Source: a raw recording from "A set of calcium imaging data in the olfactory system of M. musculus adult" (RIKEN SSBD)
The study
The authors use in vivo two-photon imaging of GCaMP in sensory neurons, their axon terminals in glomeruli, and mitral/tufted (M/T) cells, comparing activity during nasal airflow and during odors at several dilutions.

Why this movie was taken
It is one of a series of odor recordings, scanned as a narrow strip to follow single sniff cycles. A living, tracheotomized mouse receives artificial sniffing (one cycle per 0.6 s, inferred) and butyric acid 1:100 (inferred from the label) for 12 s. GCaMP3, brighter when calcium rises, is in M/T cells (dendrites in glomeruli, inferred). Stimulus times were not recorded; onset near 55 s, hence offset near 67 s, is only inferred from other trials. Both panels show the same 453 x 24 µm strip. Top: fluorescence, gray. Bottom: dF/F against the 48-53 s mean; black no change, red +30%, yellow +80%, white +150% or more, blue -25%, cyan -50%. 272 frames, 0.103 s apart, each a mean of 3 scans, cover 48.0-75.8 s of 81 s. The dF/F is blurred (4 µm); motion and bleaching are uncorrected, so shifts or drift can mimic signal changes.

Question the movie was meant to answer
Does M/T cell calcium change around the odor period, and if so where, when, in which direction, and with any relation to the sniff cycle?

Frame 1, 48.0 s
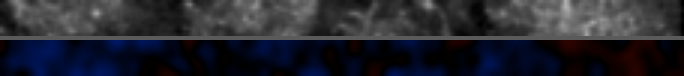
Mitral and tufted cells, the output neurons of the olfactory bulb, each send an apical dendrite into a glomerulus, where its tuft receives glutamate from sensory axons that share one odorant receptor. Periglomerular and short-axon cells, which this label should not show, add inhibition within and between glomeruli. The strip probably crosses four glomeruli. Three are bright, finely mottled patches of GCaMP3-filled tuft: one at each end and one in the middle. Between the middle one and one end lies a fourth, dimmer patch bounded by dark borders, where thin curving dendrite branches stand out against sparser tuft.

Each artificial sniff draws air over the epithelium, and in other work airflow alone activates sensory axons in about half of glomeruli, to differing degrees [PMC13116878], so M/T cells may already be rhythmically active before odor. Butyric acid should then excite glomeruli whose receptors bind it, while lateral inhibition may lower calcium in others.

Now, about 7 s before the inferred odor onset, the tufts are at rest or in ordinary sniff-driven activity. Calcium sits slightly below the pre-odor mean in much of the strip, most in the end glomerulus farthest from the dim one, and slightly above it in part of the other end glomerulus. These differences of a few percent could be one phase of the sniff cycle, spontaneous firing, or noise and small tissue movement; a single frame cannot separate them.

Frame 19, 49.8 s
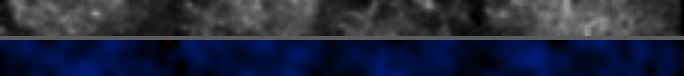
M/T cells are probably already being driven by the airflow itself: before the inferred odor onset, tuft calcium rises and falls about every 0.6 s, matching the inferred sniff period. It peaks near 48.3, 48.9 and 49.5 s, roughly 5-12% above the pre-odor mean in the end glomeruli, and falls up to about 10% below it between peaks. The current frame is one of these troughs, so its widespread low signal more likely reflects calcium being cleared between bursts than inhibition. This favors the sniff-phase reading left open at 48.0 s.

The glomeruli at the two ends swing most clearly; the middle and the dimmer fourth one swing by only a few percent either way. Airflow-sensitive sensory axons probably release glutamate each cycle, more strongly in some glomeruli, and GCaMP3's slow kinetics would blunt the true swings. Dendrites and bright spots stay in place, which argues against large sideways movement, but rhythmic shifts in depth could still contribute. No sustained rise has appeared.

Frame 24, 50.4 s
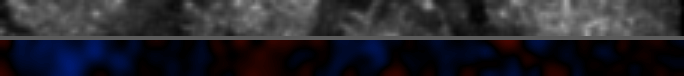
M/T tufts go through another airflow-paced cycle, and the glomeruli do not keep quite the same time. From the trough at 49.8 s, calcium begins to recover in both end glomeruli by 49.9 s. The end and middle glomeruli are about 6-12% above the pre-odor mean at 50.1-50.2 s, one sniff period after the last peak, while the dimmer fourth one reaches only about 4%. The glomerulus farthest from the fourth falls first, near baseline at 50.3 s and about 6% below it now. The middle one stays raised through 50.3 s and is still at or just above the mean, so in this cycle it swings about as much as the ends.

Sensory input probably arrives at different sniff phases, or local inhibition ends it sooner in some glomeruli; elsewhere, glutamate signals onto M/T dendrites differ between glomeruli by tens of milliseconds [PMC8059884]. The staggered decline argues against a uniform brightness artifact, but one cycle cannot establish the order, and the quick fall could include depth movement.

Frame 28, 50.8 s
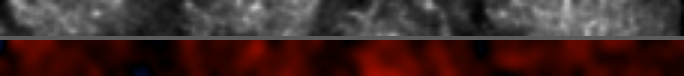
M/T cells run another airflow-paced calcium cycle. The glomeruli sit at or below the pre-odor mean at 50.5 s, with the farthest one lowest, about 9% down. The two ends and the middle are about 7-9% up by 50.7 s and largely stay up now, one sniff period after the last peak.

The farthest glomerulus only reaches baseline at 50.6 s, while the middle one and the one beyond the fourth are already slightly raised. It starts from a deeper trough, however, and climbs about as fast, so a lower starting point, not a later input, probably explains why it seems to lag. Its larger swing suggests stronger airflow drive.

The dim fourth glomerulus is the one that rises late: it is still just below the mean at 50.6 s, about 5% up at 50.7 s and now about 10%, the highest of all, when the others have stopped climbing. Its sensory input may arrive later or last longer. Low resting fluorescence could inflate its percentage, and depth movement could add to it.

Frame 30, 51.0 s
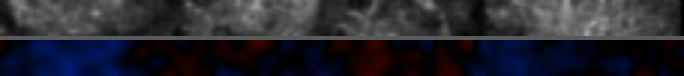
M/T tufts enter the falling phase of another airflow-paced cycle, and the staggered decline seen at 50.4 s repeats. Both end glomeruli drop from clearly raised to near the pre-odor mean by 50.9 s. The middle and fourth glomeruli are still about 5-7% up at that point. Now the farthest glomerulus is lowest, roughly 7% below the mean, the middle one is patchy around the mean, and the fourth keeps a slight rise.

Two successive cycles with an early fall at the far end and a later one in the middle and fourth make a glomerulus-specific sniff phase more likely, probably set by sensory-input timing and local inhibition. In the glomerulus beyond the fourth, the part nearest the fourth falls most, so its tufts may not act as one unit.

The farthest glomerulus swings by about 14% of its mean signal in 0.2 s, so even slow GCaMP3 follows each cycle. Bright spots in the tufts dim in place, which argues against sideways drift, but depth movement could add to the drop.

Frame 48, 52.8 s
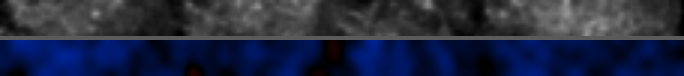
M/T tufts stay locked to the airflow for three more cycles. Calcium is raised near 51.3 and 51.9 s, only weakly near 52.5 s, and low at 51.6, 52.2 and now. As these cycles contribute to the pre-odor mean, the current widespread dip of roughly 5-10% probably marks the low phase of each sniff rather than inhibition below rest.

Response strength varies among glomeruli and cycles. At 51.9 s the farthest, middle and fourth glomeruli are about 5-9% up, while the one beyond the fourth stays near the mean. Its sensory drive may have been weaker in that sniff, or its peak earlier. The small 52.5 s rise could likewise reflect sniff-to-sniff variation.

The fourth glomerulus holds near the mean at 52.2 s, when the others are already 6-9% down, but drops with them now. That again fits a slightly later phase there. Its fine processes also look less sharp now, so depth movement may exaggerate this dip. There is still no sustained rise, about 2 s before the inferred odor onset.

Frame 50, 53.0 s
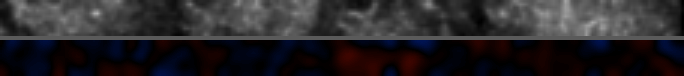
M/T tufts recover from the trough into the next airflow-paced cycle, about when one is due: earlier peaks near 51.3, 51.9 and 52.5 s predict one near 53.1 s. Calcium is still about 2-7% below the pre-odor mean at 52.9 s, then returns to around it everywhere within one more frame, so the dip at 52.8 s was brief, as expected of a sniff phase rather than lasting inhibition.

All glomeruli climb together. The farthest one regains about as much as the fourth, roughly 9% since 52.8 s, but from a slightly deeper trough, so it is just below the mean while parts of the fourth are about 5% above it. The present difference therefore says little about who leads. Fine processes in the fourth have sharpened again as its signal rose, so a return into focus may add to dendritic calcium entry there. No sustained response is present before the inferred odor onset.

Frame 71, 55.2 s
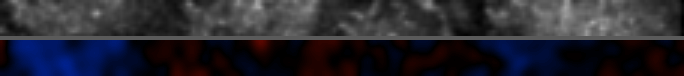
M/T tufts stay in airflow-paced cycling up to the inferred odor onset, with no lasting response yet. Calcium rises modestly across the glomeruli at 53.7 s, when a peak is due, and dips at 54.1-54.2 s.

The far part of the glomerulus beyond the fourth then stands out, averaging about 8% above the pre-odor mean and up to 10-15% in places near 54.5 and 54.9 s. At 54.5 s the others are near or below the mean; at 54.9 s they peak at only 2-6%. This rise is no larger than earlier sniff peaks, but it lasts longer, so its sensory input may have been stronger in those sniffs, or its M/T cells fired spontaneously. It comes slightly before the inferred onset and is gone by 55.2 s, so it is not yet evidence of an odor response.

Now the farthest glomerulus is about 9% down and the part of the other end glomerulus nearest the fourth is also low, while the middle one and the fourth hold near the mean. The same pattern appeared at 51.0 and 53.3 s, at nearly the same sniff phase, which strengthens the case for local differences in sniff timing over odor-evoked inhibition.

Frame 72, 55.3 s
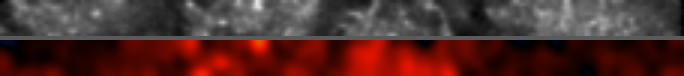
M/T tufts across the strip switch within 0.1 s from a sniff trough to a calcium rise, and in two glomeruli it is stronger than any earlier airflow-paced peak. The middle glomerulus averages about 16% above the pre-odor mean, with one spot near 45%, and the dim fourth one about 20%, reaching 30% in places; earlier peaks averaged about 5-12%. The farthest glomerulus recovers from its dip to only slightly above the mean, and the one beyond the fourth is also weakly raised, about 5%.

The rise begins about 0.2 s before the next sniff peak expected near 55.5 s, on the rising phase of that cycle, so it is probably sniff-paced. Its extra size, close to the inferred odor onset, could mean that butyric acid is adding sensory drive to the middle and fourth glomeruli, but one frame cannot show this. Fine processes in the fourth sharpen and brighten, as at 53.0 s, so a return into focus could add to the increase there. An odor response would need to persist or recur over the next sniffs.

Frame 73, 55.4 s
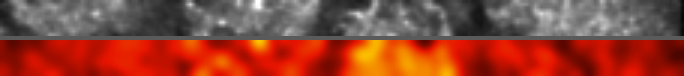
M/T tufts across the whole strip now show their strongest calcium rise so far, and butyric acid has probably begun to add to the airflow drive. The end glomeruli, near the pre-odor mean at 55.3 s, reach about 20-30% above it. The middle one is at roughly 25-40%, with small spots above 50%, and the dim fourth glomerulus averages about 50%, with spots near 70%. The middle and fourth led by a frame, so they probably receive earlier or stronger sensory glutamate.

The rise still lands near the sniff peak due at 55.5 s, as expected if odor reaches the epithelium with each inhalation. No area shows suppression.

The fourth glomerulus probably has the best-matched receptor of the four. Bright, mottled tuft now fills it between its dark borders, where the response is weaker. Its low resting fluorescence could inflate its percentage, but the simultaneous rise elsewhere favors real calcium entry. One large sniff response does not yet establish an odor response; the next cycles must show whether it persists.

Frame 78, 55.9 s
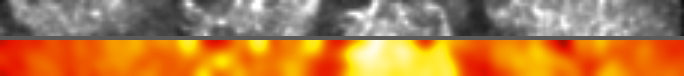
M/T cells now hold calcium high through a whole sniff trough, which makes an odor response to butyric acid, on top of the airflow drive, much more likely. The rise is fastest from 55.3 to 55.5 s. Tufts in the end glomeruli then ease back slightly by 55.8 s, when earlier cycles fell below the pre-odor mean, and climb again now. They sit about 40-70% up, and the middle one averages near 60% with spots near 80%. Sniff timing persists only as a shallow dip, probably because sensory glutamate and recurrent excitation outlast each inhalation and GCaMP3 decays slowly.

The fourth glomerulus responds most, at about 80-125%, and barely dips. Its strong response fills the mottled tuft area and stops at the dimmer borders, which fits a single glomerulus with the strongest butyric acid input of the four. Its processes stay sharp and in place throughout, so refocusing alone is unlikely to explain the lasting rise. No region is suppressed.

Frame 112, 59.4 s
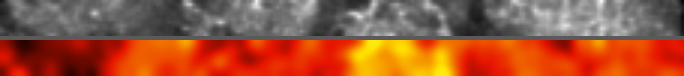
M/T cells reach their fullest butyric acid response within about a second of its start, then adapt steadily while calcium still rides each sniff. At 56.1-56.2 s the fourth glomerulus averages about 120% above the pre-odor mean, the others about 60-85%. The fourth's later sniff peaks run near 119, 105, 106 and 97%, reaching 92% at 59.1 s, while its troughs sink from about 100% at 56.4 s to about 66% at 58.9 s. Peaks and troughs both decline, so this is a loss of response and not just a low sniff phase, although the dip at 57.0 s is partly a trough.

The farthest glomerulus loses most: it still peaks near 32% at 59.1 s but is down to about 16% in the present trough. The middle one is at about 32% and the fourth about 66% now. Dimmer tissue between the farthest and middle glomeruli stays near 45-60%, so it may carry separate, weakly labelled tufts or out-of-focus signal.

The odor is probably still present. In other work, lasting odor has reduced the sensory input itself [PMC4585128], while repeated odor lowered M/T output with input nearly stable [PMC8474650], so receptor adaptation and bulbar inhibition are both possible. Structures stay in place, and such uneven loss argues against bleaching alone. No region is clearly suppressed.

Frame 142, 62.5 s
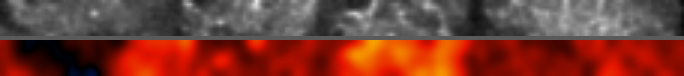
M/T tufts keep responding to butyric acid, riding the sniff cycle while the response slowly adapts. In the fourth glomerulus the sniff peaks run from about 86% above the pre-odor mean at 59.7 s through 81% at 60.9 s to about 73% at 62.2 s, and the troughs from about 61% to 45% now. The others follow: peaks in the farthest glomerulus drop from about 30% to 21%, and it is only about 4% up in the present trough. The part beyond the fourth nearest it declines most steeply in this interval, from peaks near 48% to about 32%. Because peaks and troughs sink together, receptor adaptation, weaker glutamate release or growing inhibition probably continues.

The glomeruli also keep different sniff times. In the last cycle the middle one crests at 62.2 s while the one beyond the fourth still climbs to its crest at 62.3 s, a lag of up to a tenth of a second that recurs in several of these cycles. Odor-driven input probably arrives later or lasts longer there, as glutamate timing differs between glomeruli in other work [PMC8059884]. The farthest glomerulus now touches slightly below the mean in places, too little to call suppression.

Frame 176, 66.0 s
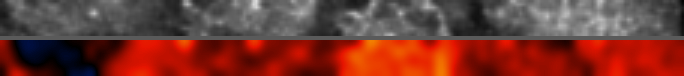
M/T tufts hold a butyric acid response kept up by continuing odor input, but it still sinks slowly, so this is not yet a true plateau about 1 s before the inferred offset. The fourth glomerulus peaks near 66% above the pre-odor mean at 62.7 s and 57% at 65.7 s, with troughs of about 40% at 63.1 s and 35% at 65.4 s; now, falling from a peak, it is near 40%. Averaged over whole sniffs, the middle glomerulus slips from about 27% to 20% and the part beyond the fourth nearest it from about 22% to 14%. The decline is slower than in the first seconds, which suggests that adaptation of sensory drive and inhibition are approaching, without reaching, a balance.

The farthest glomerulus loses almost all its lift at sniff troughs, when parts of it touch about 5% below the mean, yet it still rises to about 7-19% at each peak. Its tufts probably receive little odor drive beyond the airflow; inhibition or bleaching could contribute, but true suppression is not shown. The dimmer tissue beside it stays near 25-37% throughout, so the two respond separately.

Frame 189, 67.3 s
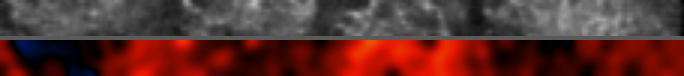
M/T tufts still ride the sniff cycle on top of the butyric acid response, right up to the inferred offset. The fourth glomerulus climbs from about 39% above the pre-odor mean at 66.2 s to 56% at 66.4 s, falls to about 31% at 66.7 s, rises again to about 52% at 67.0 s and is at about 29% now. The middle one follows, between about 12 and 24%, so sensory glutamate probably still arrives with each inhalation.

The present trough is only slightly deeper than the one before it, and the last peak only slightly smaller, as slow adaptation would give. Odor drive may be starting to fade, but the next peak must show it. The glomeruli keep their stagger: near 66.3 s the middle one has already reached its height, while the one beyond the fourth is still rising to its own at 66.4 s.

The farthest glomerulus averages about 3% below the mean at 66.1 s but recovers to about 10% above it at 66.4 s, which argues against sustained suppression. The dimmer tissue beside it stays about 20-30% up with shallower sniff modulation, perhaps slower calcium, out-of-focus signal or baseline drift.

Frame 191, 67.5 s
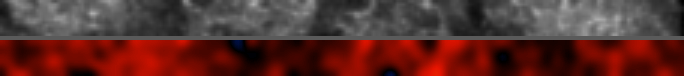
M/T cells in different glomeruli now move in opposite directions, probably because butyric acid drive is ending while the airflow drive continues. The farthest glomerulus climbs from about the pre-odor mean at 67.3 s to about 7% above it at 67.4 s and 14% now, about when a sniff peak is due. That is slightly more than its last two odor-period peaks. The fourth glomerulus, the strongest odor responder, instead keeps falling, from about 29% to 17%. The middle one stays patchy near 0-15%, and the one beyond the fourth changes little.

Clean air would still excite airflow-sensitive axons, while odor-evoked glutamate release stops and GCaMP3 signal decays. Loss of the odor would explain why only the odor-dominated tufts miss their upswing, although the fourth glomerulus may simply peak a frame later. The farthest glomerulus's full-sized sniff response again argues against lasting suppression, and opposite changes with structures in place are hard to explain by one shared focus shift.

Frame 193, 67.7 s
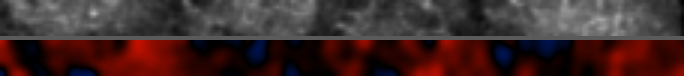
M/T cells have probably lost most of their butyric acid drive. The fourth glomerulus was due a sniff peak around 67.5-67.7 s, following the one at 66.9-67.1 s, but it falls steadily through this interval, from about 10-25% to 0-16% above the pre-odor mean, with a few spots near 20%. This makes the delayed peak I allowed for at 67.5 s unlikely. Sensory glutamate release has probably dropped, leaving calcium clearance and slow GCaMP3 decay to set the decline.

The middle glomerulus sinks to around the mean, and the farthest one loses most of its brief rise, as an airflow-only cycle would. Beyond the fourth, the part nearest it averages the mean and touches about 5% below it in places while the rest stays about 10% raised, the same split seen in troughs at 51.0 and 55.2 s. These dips look like ordinary troughs returning, though weak post-odor inhibition or bleaching could contribute. The dimmer tissue beside the farthest glomerulus stays near 17%, outlasting the others.

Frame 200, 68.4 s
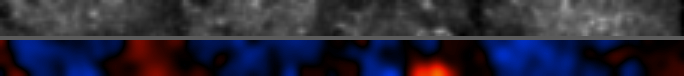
M/T cells have returned to airflow-paced activity in most of the strip, which supports the end of butyric acid drive suspected at 67.7 s, but the fourth glomerulus has fallen silent to the sniff. Tufts in the farthest and middle glomeruli dip at 67.8-67.9 s and recover by 68.1-68.2 s, when a sniff peak is due: the farthest to about 6% above the pre-odor mean, the middle to just above it. Both now fall, to about 8% and 5% below it, like pre-odor troughs. The fourth, which swung with the airflow before odor, instead slides from about 5% to 1% with hardly any upswing. Its sensory axons may be adapted or depressed after strong odor drive, or its M/T cells inhibited.

Beyond the fourth, the part nearest it stays below the mean even through the sniff peak and reaches about 12% down now, though it still swings. Local post-odor inhibition or weakened sensory input could cause this, but movement or bleaching remains possible.

One spot that climbs to about 40-50% at the strip edge of the fourth is not a general response. Fine processes there become more distinct as it rises, and neighbouring tuft dims, so a small tissue shift is more likely than local calcium entry. The dimmer tissue beside the farthest glomerulus remains about 9% up.

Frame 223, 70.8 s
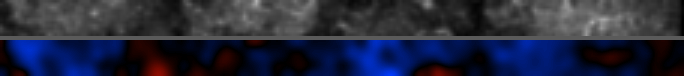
M/T cells are back to airflow-paced cycling in three glomeruli, with part of the network now sitting below its pre-odor level. Tufts in the farthest and middle glomeruli return to about the mean near 68.7 and to just below or about it near 69.9 s, two sniff periods apart and when peaks are due. They fall between these moments, the farthest to about 16% down at 70.3 s.

The fourth glomerulus, the strongest odor responder, still barely follows the sniff. Outside its raised spot it sinks gradually, its half nearest the middle glomerulus from about 5% down to about 10% down by 70 s. The adjoining part of its neighbour stays about 5-15% down, but cycles. A loss of sniff drive together with a lower baseline suggests depressed sensory release, an afterhyperpolarization or sustained local inhibition. Such patchiness argues against uniform bleaching. A small lasting tissue shift could lower the signal too, but would less easily remove the rhythm, so post-odor suppression is plausible, not proven.

The fourth's raised spot fades to about 15% while its sharp processes stay in place, which fits either tissue relaxing or calcium declining. The dimmer tissue beside the farthest glomerulus remains slightly raised over a shrinking area, so slow decay or drift is plausible there.

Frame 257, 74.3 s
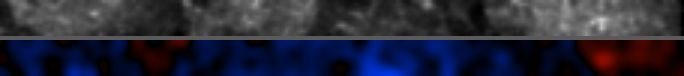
M/T cells stay in airflow-paced activity, and one stronger sniff briefly lifts the glomerulus beyond the fourth. Its part nearest the fourth cycles from about 14% below the pre-odor mean in troughs to about 5-7% below at peaks through 73.6 s, then reaches the mean at 74.2 s and is just below it now, while the rest of that glomerulus averages about 6-7% above the mean, up to 12% in places. The rise exceeds the preceding sniff peaks, so inhibition or depressed sensory input may be lifting, though a lone strong sniff response, as at 54.5 s, or a focus change could look alike.

Tufts in the farthest glomerulus keep cycling, from about 14% down in troughs to about the mean at peaks, and are about 4% down now. The fourth instead stays about 10% down, at most about 25% in places, in a nearly fixed pattern with only a trace of the sniff rhythm it had before odor. Weakened sensory drive or inhibition would explain both the low level and the lost rhythm; a lasting tissue shift could add to the former. Its raised spot disappears by about 72 s as the fine processes there fade, favouring movement over calcium decline.

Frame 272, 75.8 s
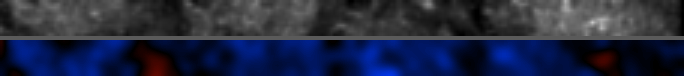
M/T tufts finish in airflow-paced cycling, and the lift beyond the fourth glomerulus does not last. The part nearest the fourth falls from about the pre-odor mean at 74.2-74.3 s to about 8-15% below it and stays low even at the sniff peaks near 74.8 and 75.3 s. My 74.3 s suggestion of lifting inhibition therefore loses support; one stronger sniff response or a brief focus change fits better.

The farthest and middle glomeruli still follow the airflow: low at 74.5, 75.1 and 75.5-75.7 s, nearer the mean at 74.8 and 75.3 s, and partly recovering now, just before the next expected peak. Sensory drive by airflow thus probably outlasts the odor response in them.

The fourth glomerulus stays about 8-13% down at every phase, lower in spots, with its sniff swing cut to a few percent peak to trough. Adapted sensory axons, depressed release or lasting inhibition after its strong odor drive would account for a low level and a lost rhythm together. A tissue shift or bleaching could lower the level without reporting calcium, so suppression remains likely but unproven. The small raised patches elsewhere stay in place, which fits drift as well as calcium.

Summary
Mitral/tufted (M/T) cells receive sensory glutamate in glomeruli, and local interneurons shape their response. The strip probably crosses four glomeruli, one dimmer at rest. From 48 to 55 s, tuft calcium rose and fell about every 0.6 s, mostly by 5-10% either side of its mean, probably because airflow itself drives sensory axons.

From 55.3-55.4 s all glomeruli rose together, and by 55.9 s calcium stayed high through a whole sniff trough. The response was fullest at 56.1-56.2 s, about 120% in the fourth glomerulus and 60-85% elsewhere. It then declined steadily, fast at first and slowly to the end: whole-sniff averages fell from about 106% to 43% in the fourth and from 49% to 4% in the farthest glomerulus, with sniff modulation throughout. Receptor adaptation and bulbar inhibition are likely causes.

From about 67.3 to 67.7 s the response collapsed, consistent with odor ending. Airflow-paced cycling continued to 75.8 s in most glomeruli, but the fourth nearly lost its rhythm and settled about 10% below its pre-odor level.

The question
The movie largely answers this. M/T calcium clearly increases around the inferred odor period: compare the trough at 52.8 s with 55.9 s, when every glomerulus is raised, most strongly the fourth. The increase lasts about 12 s and is mostly gone by 67.7 s. Three further trials of the same odor show the same rise, ranking and fall, starting within about 0.3 s of this one and each time just before a sniff peak, as expected if odor enters with inhalation. Stimulus times are unrecorded and there is no odor-free trial, so butyric acid remains the probable cause. Sniff-paced swings occur before, during and after it (49.8, 60.3-62.5, 66.2-67.3, 74.5-75.5 s), but their phase relative to inhalation is unknown. No decrease is established during odor. After it, the fourth glomerulus and the adjoining part of its neighbour are low in all four trials, which favors a real after-effect over chance drift; bleaching and stereotyped tissue movement are not excluded.

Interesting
1. Glomeruli keep different sniff times, and odor changes them. Before odor the fourth runs a few hundredths of a second late (50.8, 52.2 s); during odor the glomerulus beyond it trails the middle one by about 0.1 s (62.2-62.3, 66.3-66.4 s). The order repeats in all four trials. Sensory-input timing or local inhibition could set it. Confidence is moderate to high for the order, low for the cause; recorded airflow with faster imaging of sensory terminals and M/T cells would test it.

2. Glomeruli keep different shares of their odor response. By 66 s the fourth kept about 40% of its early whole-sniff response, the farthest under 10%. Receptor affinity, adaptation or inhibition could differ; in other work adaptation has been traced both to weaker input [PMC4585128] and to the bulb itself [PMC8474650]. Confidence is high for the difference, low for the cause; a dilution series, terminal imaging and GABA receptor block would separate these.

3. After odor, the strongest responder stopped following the sniff. Its rhythm fell to roughly a third or less of the pre-odor size in every trial, while the farthest glomerulus kept most of its own. In other work, M/T calcium suppression nearly always came with less glutamate [PMC8059884], so adapted or depressed sensory axons are a good guess, with lasting inhibition the alternative. Confidence is high for the lost rhythm, moderate that it is neural; a calcium-insensitive reference label, clean-air trials, glutamate imaging and longer recording would test it.

